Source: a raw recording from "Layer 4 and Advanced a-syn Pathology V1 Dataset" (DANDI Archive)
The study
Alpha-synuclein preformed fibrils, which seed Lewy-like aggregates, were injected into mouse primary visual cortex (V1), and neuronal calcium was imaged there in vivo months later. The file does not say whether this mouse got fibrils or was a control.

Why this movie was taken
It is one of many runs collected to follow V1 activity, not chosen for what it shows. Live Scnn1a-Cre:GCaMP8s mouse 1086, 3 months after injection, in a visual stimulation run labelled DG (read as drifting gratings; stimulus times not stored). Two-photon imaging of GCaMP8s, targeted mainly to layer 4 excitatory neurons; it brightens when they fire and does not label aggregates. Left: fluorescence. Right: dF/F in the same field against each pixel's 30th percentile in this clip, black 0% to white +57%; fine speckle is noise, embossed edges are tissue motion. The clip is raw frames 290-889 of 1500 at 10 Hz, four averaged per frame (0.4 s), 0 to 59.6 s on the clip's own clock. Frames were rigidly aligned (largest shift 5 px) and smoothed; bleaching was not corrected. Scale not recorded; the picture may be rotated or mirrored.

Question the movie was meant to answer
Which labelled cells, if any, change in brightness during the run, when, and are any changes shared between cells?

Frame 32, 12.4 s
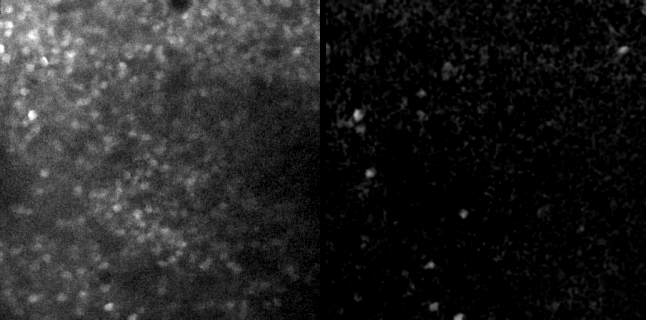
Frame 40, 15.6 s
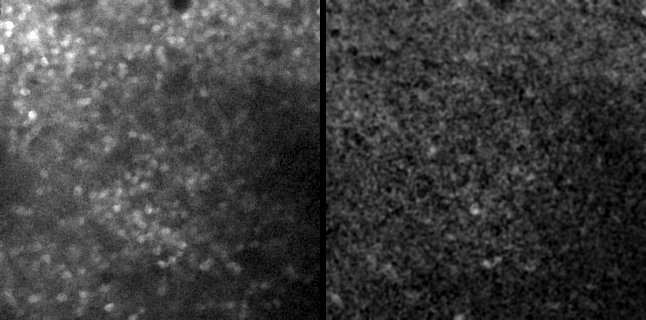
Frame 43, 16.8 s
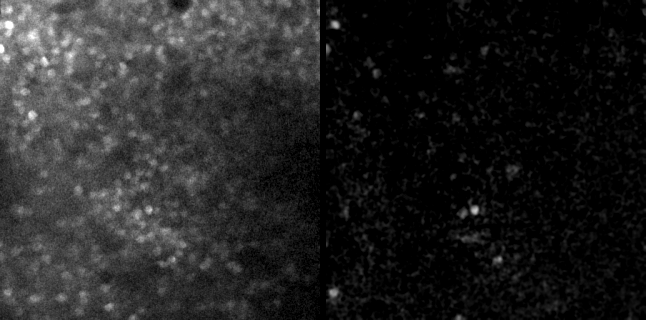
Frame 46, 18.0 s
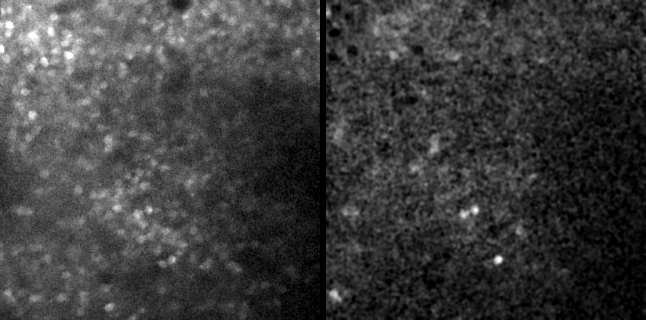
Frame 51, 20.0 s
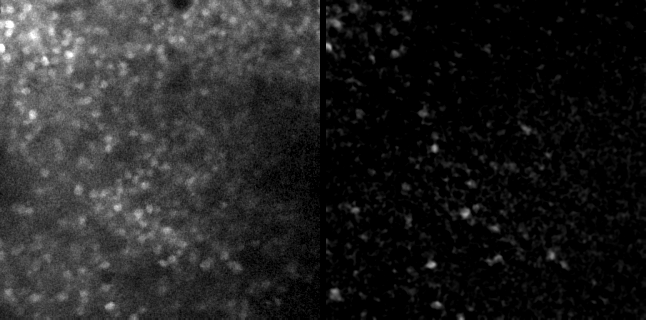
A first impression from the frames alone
Several dark spots are the same cells that fire most strongly at other times. The dark cell-sized spots are not random. The corner soma that is intense at 34.0 to 35.6 s appears dark at 15.6, 18.0 and 58.0 s. A touching corner pair raised at 32.0 and 35.2 to 35.6 s appears dark at 59.6 s, and one member is also dark at 10.8, 54.8 and 58.0 s. The side-group neuron bright at 12.4 s is dark at 42.0 to 44.0 s. Several corner cells are raised repeatedly from about 20 to 38 s, and look dark mainly before or after. This suggests a shared active epoch lasting tens of seconds, with low signal outside it. Inference: slow excitability or arousal states, recovery or inhibition after strong firing, or a stimulus block that favours these cells. Each pixel's percentile baseline exaggerates the contrast, and slow axial drift could bring the corner in and out of focus.

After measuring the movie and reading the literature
Dark spots are resting cells against brightened background
Some nerve cells that light up for long stretches look like dark spots at other times, mostly because they have returned near their own resting brightness while the surrounding tissue is brighter and the display's reference level was set partly by their active periods.

What cannot be tested comes first. No stimulus or behaviour times are stored and only 600 of 1500 raw frames are given, so neither the cause of the bouts nor the cells' floors beyond this minute can be known.

The first reader saw dark spots in the change map and matched several to cells that shine at other times. For the named cells this is right: 11 of 11 cell-frames are darker than their surround, and the same cells are bright when reported. Strict dark events fall on somata in 86% of cases against 17% by chance. As a general rule it is weaker: only 6 of the 20 most active cells darken repeatedly, and brightness-matched tests disagree.

Neurons here lie in glowing neuropil, which rises 10-22% in the dark frames while the cells stand between 11.5% below and 7.4% above their own 30th percentile. That percentile is the display's zero. A cell active for a large part of the clip has its zero set above rest, so rest looks dark whenever the surround brightens. Forbidding any value below the cell's floor keeps at least 68% of the darkness in 11 of 11 named frames; dilution of neuropil in a brighter cell gives 8-52%. Low-state baselines taken from other frames leave 6 or 13 of 256 dark cell-frames. Against this, clamping keeps only 102 of 256 field-wide, and a steady-cell simulation makes dark frames almost only through noise (164 with, 1 without), so beyond the named cells the account is looser.

Measured from a fixed floor, 9 of the 11 frames lie at or below the 10th percentile, 3 by more than 1 SD, the lowest at -2.5. Drift correction changes this little. Across 80 active cells the floor after the biggest bout is not lower than before (+0.05 SD, p=0.26). Suppression is therefore not shown, though a small dip in one or two cells is not excluded.

The reader's active epoch is partly borne out. Floors are higher at 20-38 s in 4 of 4 named cells, so the stated refutation, one stable floor, was not met. But the side cell peaks at 12 s, all three corner cells also fire outside the window, and only 6 of 34 active corner cells show a raised floor, against 10 of 179 elsewhere. The scan-corrected p is 0.049.

Processing could produce the darkness: the baseline comes from this 60 s excerpt, and four-frame averaging and smoothing do not remove it. Five of five other movies show dark spots on brighter cells, with the activity link in two. Nearest opened paper is FISSA. My verdict: real cells and real bouts, darkness mainly a baseline effect, about 85% likely.

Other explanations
1. Recovery or inhibition below rest after strong firing, about 5%. Against: floor after the biggest bout minus before, 80 active cells, median +0.05 noise SD, p=0.26 (232 inactive controls -0.23); no planted dip was used to show its sensitivity. Soma is dark both before and after its main bout. For: 9 of 11 named frames are at or below the 10th percentile, 3 by more than 1 SD, though frames were picked for being dark.
2. Shared slow active state, 20-38 s. As the cause of bright bouts and of the raised baseline in a few cells: about 40%. For: floor raised in 4 of 4 named cells; 6 of 34 active corner cells rise by more than 1 SD against 10 of 179 active cells elsewhere; soma-pair slow correlations 0.52 and 0.86. Against: 28 of 34 active corner cells do not rise, median +0.14 SD; scan-corrected p=0.049 in 39 corner cells, and other neighbourhoods reach equal windows at the clip start; soma-side correlation 0.07; corner pairs average 0.049 against 0.037 elsewhere. The window was chosen after seeing the data. Arousal, gratings or chance cannot be told apart.
3. Bleaching or axial drift, sole cause about 5%. Quiet cells vary between 0.939 and 1.063 of their median contrast, falling to about 45 s then rising to 1.002, not steadily. Drift correction leaves the four raised floors and moves the two lowest frames only to -2.1 and -1.6 SD, so it explains little.
4. In-plane motion, under 2%: residual shift at most 0.5 px.
5. Clipping: left-panel clipping is 0.4-17% of pixel-frames in named cells, mainly bright frames; it limits peaks, above all pair-left's.

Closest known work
Nearest opened: PMC5823956 (FISSA; passages). Same: neuropil adds to soma signal, and processing can make negative transients; its own F0 is the 5th percentile. Differs: its dips come from explicit subtraction, here from a high per-pixel percentile baseline plus surround rises. What is left as new is only this example, not a new principle.
PMC8815790 (TUnCaT; passages): background makes false transients; concerns false rises.
PMC8032960 (F0 choice; passages): baseline choice changes results and can give negative amplitudes; different tissue, rats self-administering cocaine.
PMC8643497 (striatal fibril seeding; passages): in vivo GCaMP6s, neuropil correction, sliding 8th-percentile baseline; the passages read do not mention dark cells.
PMC12021030 (multisecond arousal cascades; not opened, abstract): a lead only.

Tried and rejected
First dark-spot run used the wrong unit and failed. At a loose -6% threshold (7,236 events, 21% on somata against 13% chance), darkness did not track peak activity (rho -0.09, p=0.10); it tracked neuropil level (-0.61) and resting contrast (-0.35), and with those held fixed, more active cells were slightly less dark (partial +0.11, p=0.04). Brightness-matched activity of dark against other cells: p=0.23 and 0.18 at -10 and -12%, p<0.001 at -6 and -8%, p=0.004 by trace. Left-panel reconstruction of the right panel was moderate (r=0.91, slope 0.87). Registration script failed once, rerun in a check. Corner p=0.004 for the fixed window set aside as chosen after the fact. Steady-cell simulation as proof of dilution: withdrawn after the noise-off run. My first draft called the pair's right member a failed detail; the reader had said only one member was dark at 10.8, 54.8 and 58.0 s, which fits pair-left.

